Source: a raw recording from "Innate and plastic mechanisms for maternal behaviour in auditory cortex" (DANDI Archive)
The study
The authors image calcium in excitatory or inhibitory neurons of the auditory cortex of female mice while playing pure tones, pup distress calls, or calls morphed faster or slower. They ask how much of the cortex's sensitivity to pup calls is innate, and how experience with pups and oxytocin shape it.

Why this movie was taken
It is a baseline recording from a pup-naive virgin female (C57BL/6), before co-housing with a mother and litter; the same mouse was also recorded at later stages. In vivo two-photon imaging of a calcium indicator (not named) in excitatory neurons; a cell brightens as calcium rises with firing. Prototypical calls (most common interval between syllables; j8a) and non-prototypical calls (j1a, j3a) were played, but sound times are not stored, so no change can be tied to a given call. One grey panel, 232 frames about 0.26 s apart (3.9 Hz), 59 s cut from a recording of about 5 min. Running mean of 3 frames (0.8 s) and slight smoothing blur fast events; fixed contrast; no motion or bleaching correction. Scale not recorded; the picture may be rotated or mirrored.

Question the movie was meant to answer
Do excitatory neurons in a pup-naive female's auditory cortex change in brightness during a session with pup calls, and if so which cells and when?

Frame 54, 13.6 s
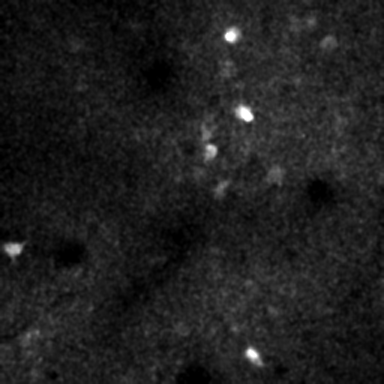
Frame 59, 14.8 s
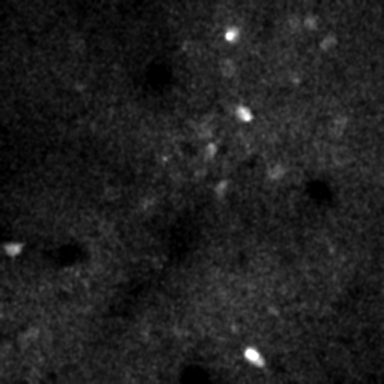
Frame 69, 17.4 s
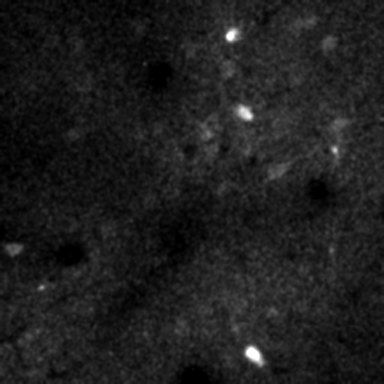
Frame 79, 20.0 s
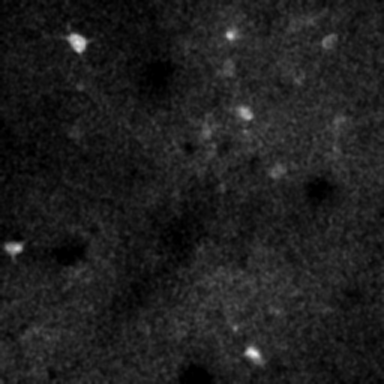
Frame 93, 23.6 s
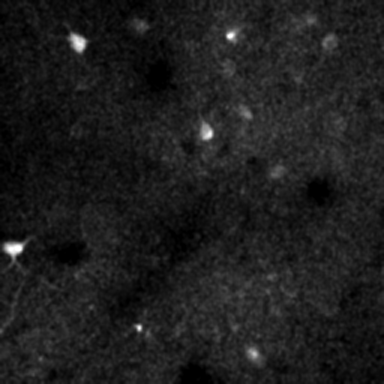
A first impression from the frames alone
The same late set of structures appears after both bursts of the ring-like cell. Seen: about 1-1.5 s after the ring-like cell brightens at 13.6 s, a compact spot, a dim soma by the dark band and a faint ring-like outline show at 14.8-15.1 s. After the stronger burst at 38.4-38.7 s, a matching set at nearly the same places shows at 40.2-41.2 s, brighter. The notes call the 40.2 s spot new, but it seems to sit where the 14.8 s spot was. A spot at nearly this place also shows at 52.2 s, at the narrow body's peak. Inference: this could be a repeated delayed sequence, in which one local group fires and a second group or a process follows about a second later, by a slow recurrent route or separate input. Such a delay is long for direct synaptic transmission. The main rival is a repeated focus shift after each burst, for example from a body movement, because vessel edges and the ring below the upper neuron also sharpen at these times. That would itself link bursts to movement or arousal.

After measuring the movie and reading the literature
Same late structures brighten after two bursts
In a mouse's hearing cortex, the same three faint structures brightened one to two seconds after the two largest of four bursts of a nearby cell, but this did not clearly repeat in two other recordings of the same field, and its cause is unknown.

The cause cannot be decided from this clip: sound times, animal movement, focus depth and the rest of the recording are missing. What can be seen is that a ring-like cell burst four times, and after the two largest bursts (frames 54 and 152) the same faint structures to its left brightened: a compact spot, a soma by a dark band and a faint ring. The spot and faint ring are clear both times; the band soma is weak the first time (1.8 MAD), so all three pass 4 MAD after 1 of 4 bursts. The faint ring has the same shape both times, the spot is borderline and the soma is not separable from chance by shape. A blind grid also finds more shared late sites than expected, 7 against 0.6, or 5 with windows one frame later.

The ring cell as driver is not well supported. Delays go from about 0.9-1.4 s to about 2 s. Without the two events the lagged correlation falls to 0.13-0.18. In a second recording of the same field, 0 of 8 bursts are followed by a clear trio; in a later recording, 0 of 2. In its favour, two of those eight bursts have a weak trio afterwards and joint shift tests are near 0.05 (0.038 here, 0.056 there), but there the trio was as high before bursts as after.

A second population event fits somewhat better. The large episode has two volleys in the neuropil, at frames 151 and 158, and the late structures rise with the second. This is clear in 1 of 2 episodes. The first has only a weak left-side rise, and the full trio passes 4 MAD at 1 of 5 left neuropil peaks here and 0 of 2 in the second recording. Only the band soma tracks neuropil in both.

Focus or movement remains possible: displacement steps occur near both episodes, the backgrounds resemble each other, and one vessel sharpens slightly in both late windows. Most vessels do not, and the displacement outlasts the structures. The 0.8 s running mean blurs timing and could smear onsets by about a quarter second either way; it could not create a 1-2 s delay. A single plane with no z reference could hide or reveal a cell. The 59 s excerpt shows only four bursts, so a chance pairing may look like a rule.

Coordinated ensembles in auditory cortex are known, as are offset and movement-related activity. What is left as new is one set seen late in two episodes of one movie. The source paper could not be opened.

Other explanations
1) Fixed delayed chain from the ring cell or its group, about 12%. For: trio after its two largest bursts; lagged ring to faint ring r 0.75, reached by 0 of 4,766 distant pairs; joint circular-shift p 0.038 here and 0.056 in rec_15981020. Against: 2 of 4 bursts here; 0 of 8 and 0 of 2 clear repeats elsewhere; in rec_15981020 the joint level before bursts (1.05) is at least that after (0.85), and in rec_15981048 p 0.71; delays differ by 0.6-1.1 s; lagged r falls to 0.13-0.18 without the two events. 2) Coincidence among sparse, independently active elements, about 25%. For: two events; whole-field sequence similarity only 91-97th percentile. Against: blind recurrence 97-99th percentile. 3) Focus or movement bringing structures into view, about 17%. For: displacement steps near frames 50 and 143-157; background similarity of the late windows at the 97.8th percentile and burst windows at 99.6th; vessel 3 contrast raised in both late windows (1.44, 1.57 MAD) and a dark hole in one (1.55). Against: other vessels and hole are within about 0.7 MAD; displacement persists to about 188 after the trio fades. z is not measured. 4) Sound-locked late or offset response, or a second call: not separable; it is one possible trigger within the best explanation. 5) Splice, duplicate or noise, about 1%: no duplicate frames.

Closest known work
PMC6737089 (opened in passages), nearest: two-photon mouse A1, ongoing and evoked firing grouped into coordinated ensembles. Same: groups of A1 neurons active together across frames. Differs: 30 Hz, many neurons, no report in the passages read of one set following another by 1-2 s. Left as new: only that one set of three structures recurred late in 2 episodes of one clip. PMC13725235 (opened in passages): auditory offset responses including two-photon data; sound times known there, unknown here. PMC8673837 (opened in passages): cortical offset responses, electrophysiology. PMC13326863 (opened in passages): whisker or body twitches and auditory cortex activity; movement measured there. PMC8387235 (opened in passages): pup-call responses and oxytocin, no such sequence in the passages read. PMC8376248 (not opened, abstract): recurring ensembles in visual cortex. PMC7677212 (source): could not be opened.

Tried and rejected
Corrected from the first version: rec_15981048 does match the field locally (r 0.74, shift 37, -7 px), so it is now tested; 'vessel contrast flat' was wrong for one vessel and one hole; the rec_15981020 result is 0 of 8 clear but 2 of 8 loose; the confidence in a second population event was too high. Rejected: duplicate frames, a clear stimulus period in population activity, ring-triggered lag correlation in rec_15981020 for each part (r 0.24, 0.06, -0.01; p 0.08, 0.5, 0.82). The single-region circular-shift result of 0 of 202 in the main movie is not taken at face value because regions were chosen from the same two events.

